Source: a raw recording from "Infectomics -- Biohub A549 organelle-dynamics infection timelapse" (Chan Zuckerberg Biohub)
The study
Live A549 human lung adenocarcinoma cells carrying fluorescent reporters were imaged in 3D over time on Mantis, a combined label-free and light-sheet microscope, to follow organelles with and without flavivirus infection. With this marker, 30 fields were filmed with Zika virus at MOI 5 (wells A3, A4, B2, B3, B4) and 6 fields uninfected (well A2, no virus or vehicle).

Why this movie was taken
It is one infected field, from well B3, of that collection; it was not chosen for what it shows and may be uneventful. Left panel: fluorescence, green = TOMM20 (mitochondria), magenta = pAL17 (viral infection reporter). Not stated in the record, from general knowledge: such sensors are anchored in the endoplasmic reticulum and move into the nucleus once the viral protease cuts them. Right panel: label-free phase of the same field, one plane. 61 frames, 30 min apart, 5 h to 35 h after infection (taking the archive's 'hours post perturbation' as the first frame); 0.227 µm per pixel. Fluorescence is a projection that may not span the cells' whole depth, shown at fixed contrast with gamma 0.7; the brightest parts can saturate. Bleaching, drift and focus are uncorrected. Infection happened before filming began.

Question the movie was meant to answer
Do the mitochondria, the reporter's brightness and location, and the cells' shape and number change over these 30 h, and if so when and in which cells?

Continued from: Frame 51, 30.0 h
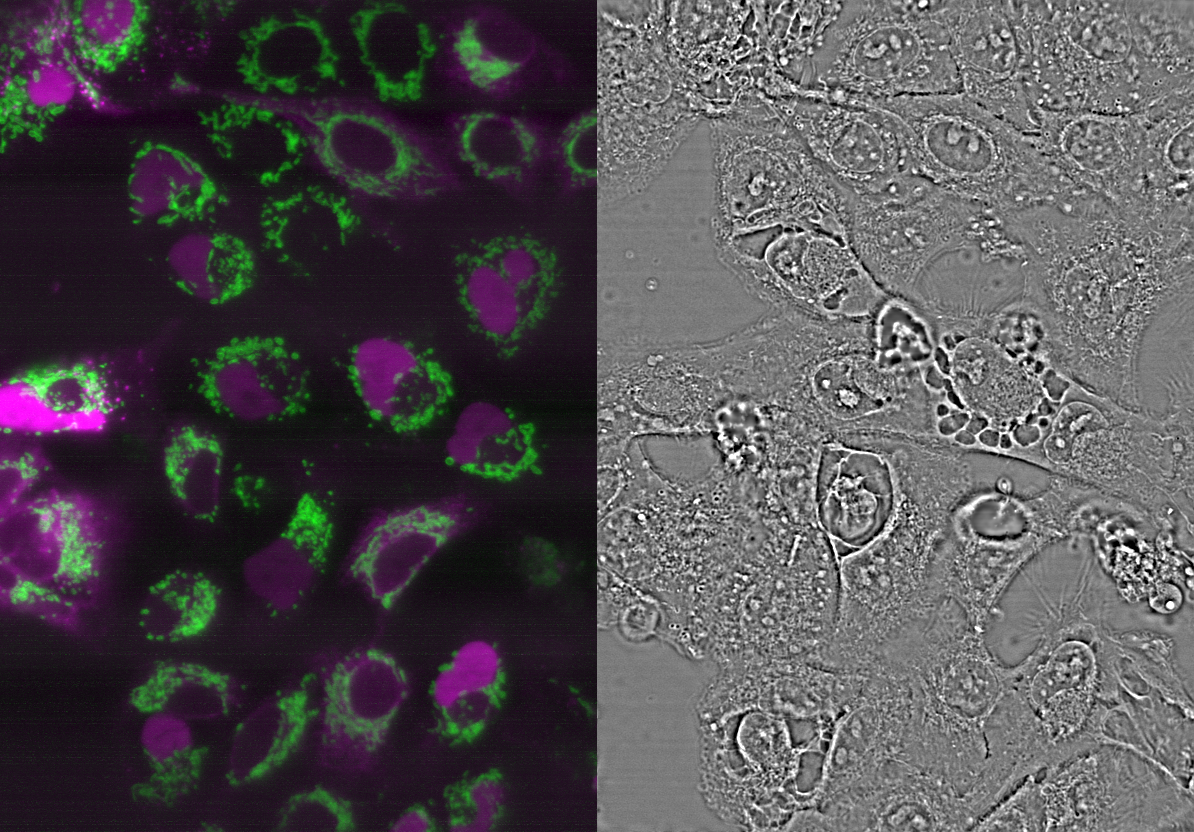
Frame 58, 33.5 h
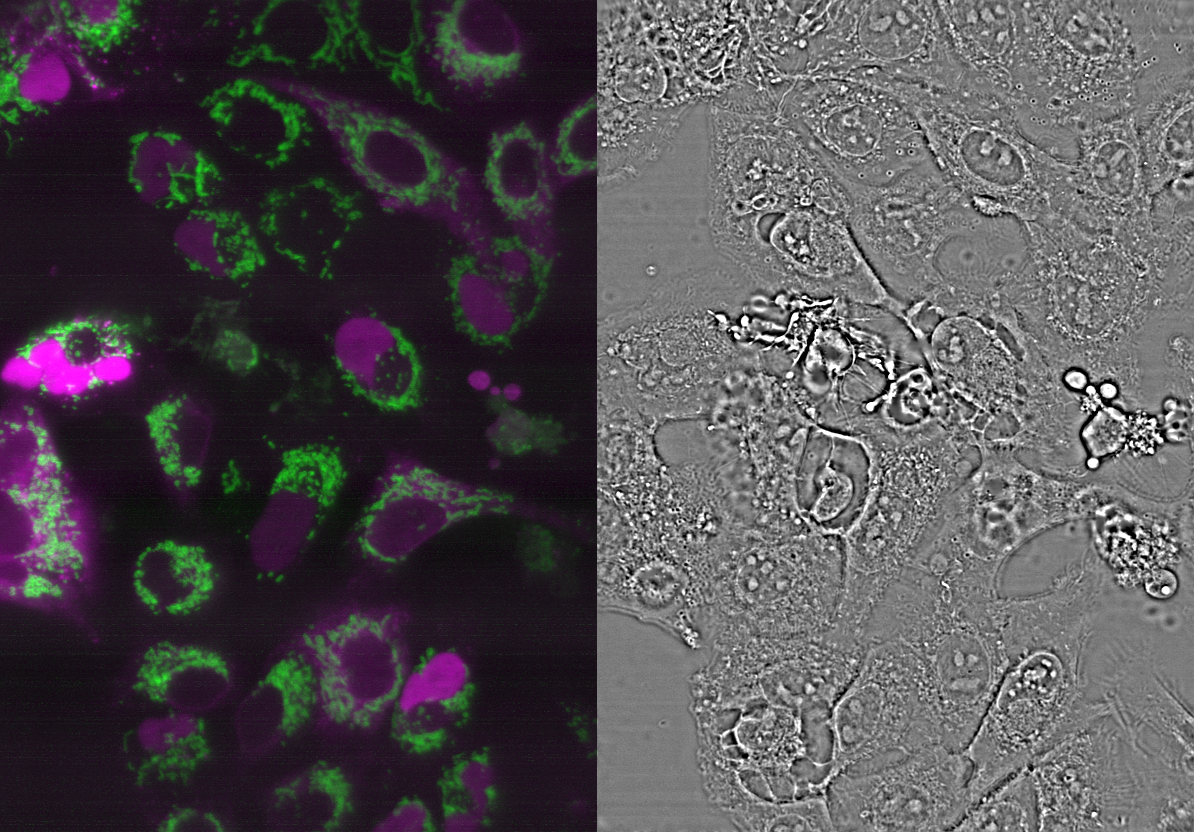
Two reporter-positive cells with mitochondria-ringed zones have died, strengthening the association between that compartment and death. The cell left of centre kept its ring at 31.5 h. By 32.0 h its margin had drawn into a smooth, convex outline, its TOMM20 had thinned to sparse puncta in a faint diffuse haze, and its nuclear pAL17 had dimmed; blebs followed by 32.5 h. Mitochondria were therefore lost as the cell changed shape and before it blebbed, which suits apoptosis, though focus could contribute. Its right-hand counterpart still had a ring and nucleus at 32.0 h, but by 32.5 h only remnants of TOMM20 were left, and by 33.0 h it was a shrunken body with diffuse TOMM20 and a pAL17-filled bleb, presumably released reporter.

At the left edge, the saturated nucleus has become strongly lobed around its zone while its mitochondria persist, consistent with deformation by a viral factory or early nuclear breakdown.

The clear compartments around the central cell have largely resolved without killing it, favouring retraction gaps over vacuoles; others persist around a lower-left cell. The recent central-lower daughters have spread, keeping tubular mitochondria and largely cytoplasmic reporter, consistent with little cleavage.

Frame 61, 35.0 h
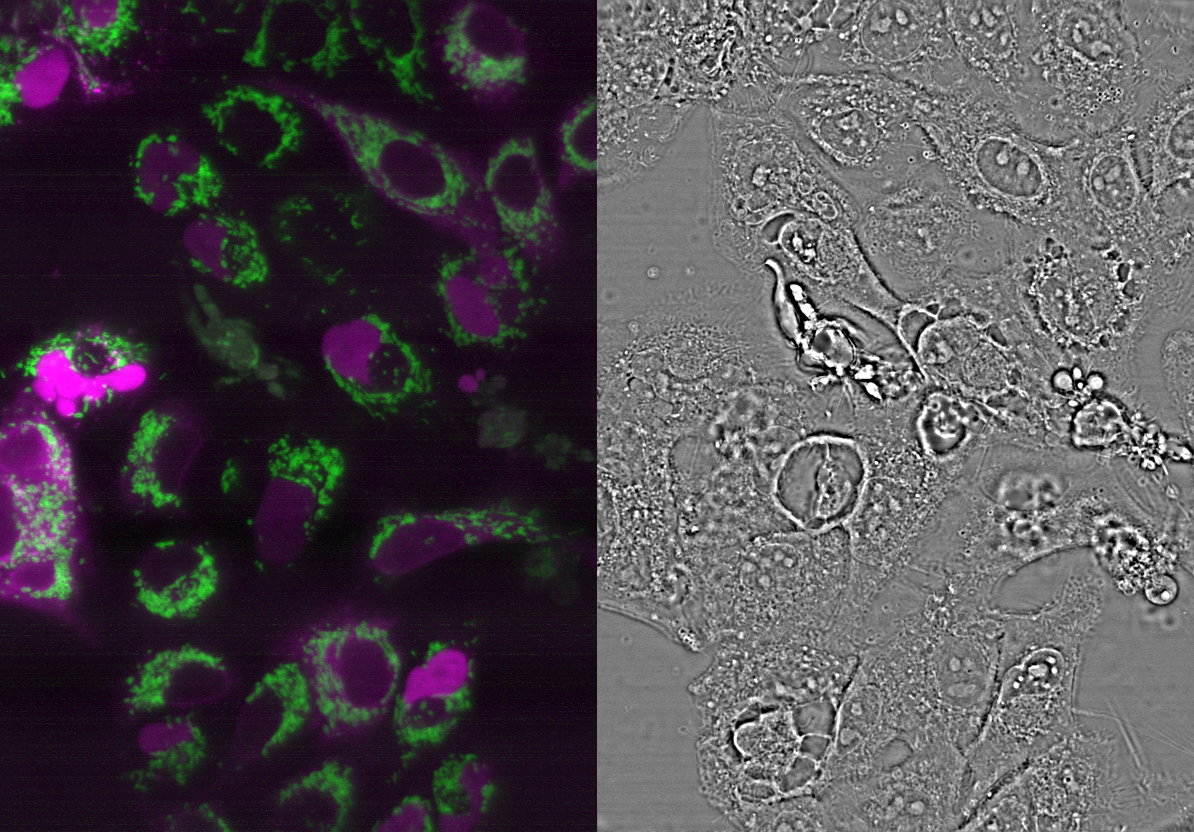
The most heavily reporter-loaded cell, at the left edge, is alive as the movie ends. Its saturated nucleus has split further into rounded lobes around the zone, while its short mitochondria stay crisp, so nuclear breakup is running ahead of mitochondrial collapse. Saturation could hide thin connections between lobes. The central bright nucleus is also more deeply indented, and its mitochondrial ring has loosened.

At the right, a pAL17-positive cell was flat at 33.5 h and has since contracted onto a ragged, granular margin. Its nuclear reporter is still confined, so its envelope is probably intact; stress, early death or mitotic entry remain open.

The two newly dead cells are decaying, and the released pAL17 bleb is fading. A low-reporter cell near the top is losing TOMM20 signal, through decline or focus.

The clear compartment near the centre has rounded into a smooth circle around a shrunken low-reporter cell, hung on a strand and keeping only a small patch of mitochondria. This daughter of the 16.5 h division has sat in such a halo for many hours. Its neighbours probably hold the gap open under tension, although a cell taken up inside its neighbour would look similar.

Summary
Zika translates and replicates on ER membranes. Its protease should free pAL17 from a presumed ER anchor, letting it enter the nucleus. At 5–10 h the cells moved and divided, with mostly tubular mitochondria, and many nuclei already held pAL17, as nuclei in uninfected wells also do. Mitosis dispersed this signal and both sisters regained it within about an hour, which suggests re-import of soluble reporter.

From about 10 h nuclear pAL17 rose in a few cells: by about half at lower right by 12.5 h, and to nearly double in the central cell between 9 and 21 h. Uninfected nuclei fell to about half from 8.5 to 21 h, so these rises fit protease release. Cytoplasmic puncta thinned too, but they do so without virus. From about 15 to 24 h, mitochondria in several of these cells encircled a juxtanuclear zone, and nuclei flattened or became lobed beside it. This zone is probably an ER-derived viral factory; in other cells Zika builds such a ring-shaped compartment beside a bean-shaped nucleus (PMC8699624).

About nine cells died, probably by apoptosis, between 12.5 and 33 h. They included four with ringed zones (23 h, 24.5 h and two at about 32–33 h), but also low-reporter cells. Cells without strong nuclear reporter kept dividing, notably at 26–30 h. The field therefore responded unevenly, with dying, deformed and proliferating cells side by side at 35 h.

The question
Partly answered. Mitochondria fragmented in two central low-reporter cells from 7.5 h: one divided at 16.5 h and lost a daughter at 24.5 h, the other died by 26 h. Mitochondria rearranged into rings in reporter-positive cells from about 15 h; TOMM20 collapsed around death. The reporter brightened in only some nuclei, against a general fading, and those nuclei mostly dimmed again after about 22 h. The two brightest came in from outside the field already bright, one at the right edge and one, saturated, at the left edge at 26.5 h. Nuclear deformation is clear at 14.5, 24 and 35 h. Sampled frames of two uninfected fields showed no comparable nuclear brightening, no clear hollow rings with indented nuclei and little blebbing, while another infected well showed similar bright, deformed nuclei; this supports a viral cause, though not cell by cell. Deaths removed cells while divisions added others, so the net number is uncertain as cells also crossed field edges. Early nuclear signal and uneven expression still prevent firm attribution in any one cell.

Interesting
1. Mitochondria ring a zone that indents or lobes the nucleus. It could be a viral factory or an enlarged centrosome-Golgi region, or both, since Zika replication sites gather at the microtubule-organising centre in A549 cells (PMC13288479). I am confident of the arrangement, moderately of the viral reading. Staining for NS3, double-stranded RNA, Golgi and centrosome, with a protease-dead reporter, would test it.

2. No cell with both strong nuclear reporter and a ringed zone visibly divided. The upper-left pair, born of separate divisions at about 6.5 and 8.0 h, stayed undivided to 35 h while others entered mitosis; the later-born cell's sister died at 19 h. Infection may delay the cycle, but few cells were followed, so confidence is low to moderate. A FUCCI reporter combined with endpoint viral staining, against uninfected wells, would test it.

3. Clear compartments appeared and resolved beside cells from about 17 h, and one closed into a smooth circle around a shrunken low-reporter cell by 35 h. I saw none like them in sampled frames of two uninfected fields. They are probably gaps opened by retraction, though virus-induced vacuoles, or a cell enclosed by its neighbour, remain possible; confidence is low. A membrane marker in 3D with a fluid-phase dye added just before imaging would show whether they open to the medium.

